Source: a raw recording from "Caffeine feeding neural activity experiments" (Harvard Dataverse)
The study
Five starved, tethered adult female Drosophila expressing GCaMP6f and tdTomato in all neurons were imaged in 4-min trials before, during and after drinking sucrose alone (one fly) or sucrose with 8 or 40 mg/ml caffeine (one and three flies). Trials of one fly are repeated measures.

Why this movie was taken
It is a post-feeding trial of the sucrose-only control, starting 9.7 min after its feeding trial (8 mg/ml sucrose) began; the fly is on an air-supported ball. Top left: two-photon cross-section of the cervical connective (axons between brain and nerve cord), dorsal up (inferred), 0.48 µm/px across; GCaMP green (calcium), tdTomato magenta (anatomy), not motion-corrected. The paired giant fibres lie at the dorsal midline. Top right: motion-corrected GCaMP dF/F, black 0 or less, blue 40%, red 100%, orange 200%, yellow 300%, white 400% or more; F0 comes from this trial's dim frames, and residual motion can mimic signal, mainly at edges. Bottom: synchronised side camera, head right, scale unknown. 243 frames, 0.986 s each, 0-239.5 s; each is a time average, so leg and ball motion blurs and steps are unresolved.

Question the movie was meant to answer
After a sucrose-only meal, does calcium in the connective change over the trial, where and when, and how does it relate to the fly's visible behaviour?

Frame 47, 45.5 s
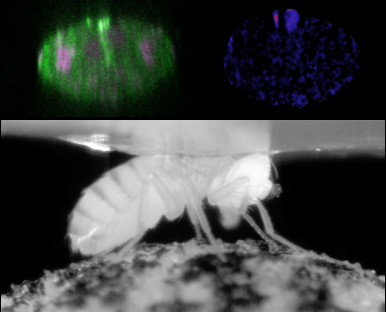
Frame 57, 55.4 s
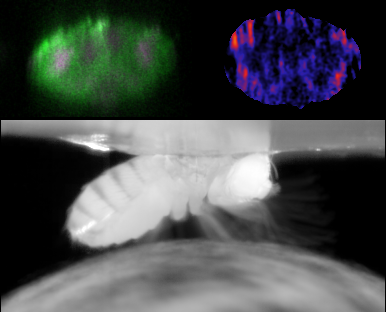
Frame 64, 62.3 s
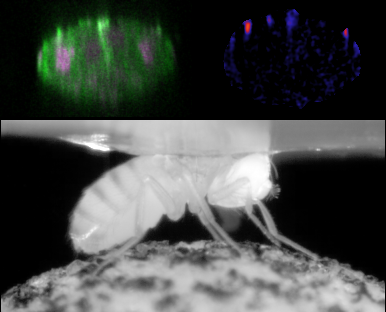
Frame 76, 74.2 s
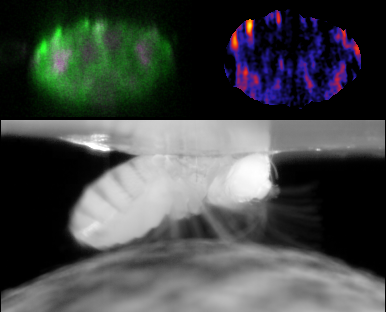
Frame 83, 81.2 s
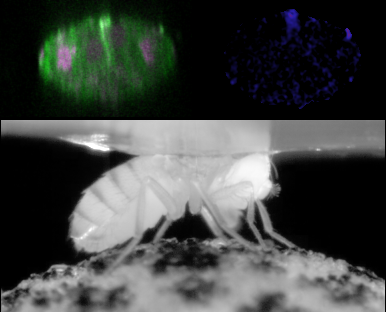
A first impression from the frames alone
A slow dorsal-midline signal starts late in some walks, outlasts the stop, and is absent at other stops. Seen: the patch is clear at 45.5, 62.3, 81.2 and 239.5 s, when most other axons are quiet, with brighter raw GCaMP at the end. The notes place its start in the preceding movement and its decay over one to four seconds. It is absent in the quiet stances at 12.9, 34.6, 40.6, 93.0, 157.4, 170.2 and 225.6 s, so stopping or proboscis extension alone does not produce it. Inference: something about the preceding walk may decide whether it appears, such as effort, turning or an arousal or internal-state signal. Slowly cleared calcium, a slow neuromodulatory axon group or tissue displacement at the dorsal edge remain possible. It also occurs before the meal according to the notes, so feeding is not required.

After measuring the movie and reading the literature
A midline nerve signal outlasts a fly's walk
In one tethered fly, a small patch at the top midline of the neck nerve bundle brightened around walking and, in 14 of 15 stops where it could be measured, faded more slowly than one side strand, both before and after a sugar meal; a second fly, with one usable stop, did not show this.

Two tests this claim needs are missing: the fall of the patch after removing tissue motion, and a second fly with several stops. The one usable stop in a second fly went against it: a midline site lit in walking was gone within about three frames.

What is seen, in two trials of one fly, is this. Strands in the neck connective light up in walking, and the two I measured, both on the left, go dark within one to two seconds of a stop. A patch at the dorsal midline, beside the probable giant fibres, fades more slowly: slower than the lateral strand in 14 of 15 selected stops and than the dorsolateral in 13 of 15. After about three seconds it keeps a median 54% against 8% after the meal, and 56% against 31% before it. The stops were chosen for length and a lit patch; of 11 long stops in the main trial 6 qualified, and in one left out the patch rose. A right-side spot also lingers in some quiet frames and was not measured.

Could the processing make this? One-second averaging and the shared display apply to strands and patch alike, so they should not by themselves create a slower fall. Residual motion at the dorsal edge could. In still frames green rises 38% with tdTomato up 4%, and the green-to-red ratio falls as slowly as green. But tdTomato moved by up to 15% in single stops, the red pattern predicts up to 59% of patch variance, and after its removal the patch is no more persistent than the lateral strand in the main trial. Forelegs and proboscis also move in some tails.

The first description needs narrowing. Only 7 of 14 onsets come at a bout's end. Absence at other stops is graded, and movement dims the site. Walking vigour predicted its size before the meal (rho 0.70, 12 stops) but not clearly after (0.36, 15 stops). Onsets coincide with a posture change, but the ball-rim step is not significant and the link is lost or reverses once motion is removed, so no trigger is claimed.

The likeliest reading is slower calcium in one or a few midline axons; firing, clearance, direction and cell type are untested. The source paper reports walking-related fluctuations and caffeine waves, not this. Nearest by place are rest-encoding descending axons near the giant fibres (PMC9605690), and by posture the moonwalker ascending neurons (PMC6197219). What is left as new is the slow tail, in one fly.

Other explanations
(a) Tissue displacement or focus change at the dorsal edge as main cause: 0.25. For: the red pattern plus shifts predicts patch green with cross-validated R2 0.59 in both trials (ratio 0.43 and 0.55), and tdTomato at the site steps with posture. Against: +38% v +4% in still frames; the ratio falls as slowly as green. Prediction errors go both ways: 0.89 seen v 0.43 predicted at frame 242, but 0.30 v 0.44 at frame 35 and 0.18 v 0.34 at frame 94. The red pattern also predicts the lateral strand (0.68, 0.84), so it carries walking and 0.59 is an upper bound. (b) Foreleg movement or proboscis extension continuing after the ball stops: 0.1, not tested; both are visible in some tails, though other stops with the proboscis out lack the patch. (c) Non-linear sensor decay: 0.05; the patch is smaller than the strands yet slower. (d) Non-axonal midline source: 0.05, not tested. A trigger by limb push-down, as in dMANs, could coexist with any of these: 0.15. For: thorax-darkening steps (partial r -0.62 and -0.55) and forelegs forward (0.44 and 0.22), p < 0.005 by circular shift. Against: the ball-rim rise seen in averages is not significant as a step (p = 0.25); the stage plate darkens too, so lighting may change; in main the site is only at the 80th percentile of pixels (97th pre); after motion removal thorax r is 0.13 and 0.07 (p = 0.07 and 0.26), foreleg r +0.14 (p = 0.07) and -0.19 (p = 0.013), opposite signs, and in main the lateral strand then shows as much (0.19, 0.29).

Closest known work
Nearest opened: PMC9605690 (passages): rest-encoding descending neurons lie medially close to the giant fibres, walking-encoding ones dorsally. Same: place and plane. Differs: those track rest; this rises around walking and decays in rest. It warns that indicator decay (~1 s) carries signal into the next behaviour. What is left as new: a midline patch whose fall is slower than two neighbouring strands, in one fly. PMC6197219 (opened, passages): dMAN ascending axons in the same plane report limb push-down; no multi-second tail in the passages read. PMC10076225 (opened, passages): ascending neurons encode walking, rest and ball pushing; putative neuromodulatory midline ones were left out. PMC9411199 (opened): source, caffeine waves. PMC4393157 (abstract only): dopaminergic descending neurons follow leg movements. PMC10168698 (abstract only): global brain activity in walking. PMC11446846 (abstract only): halting neurons.

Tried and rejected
Push-down posture as trigger: strong raw link in both trials, but shared by tdTomato, not significant for the ball rim, and lost or inconsistent after motion removal. Meal-dependence: the signal is present before the meal. Late-onset rule: 7 of 14 only. Autocorrelation, raw and after motion removal, shows no special slowness of the patch. Decay constants (8.4 v 1.4 s main; 5.5 v 2.3 s pre) depend on the chosen floor and are not relied on; fractions remaining also use a floor, the 10th percentile of still frames for each region. Bout predictors: differ between trials. Second fly: one stop, against. Not run: decay after motion removal, right-side strands, leg and proboscis tracking in the tail, a chance level for late onset; turning cannot be measured from the side.

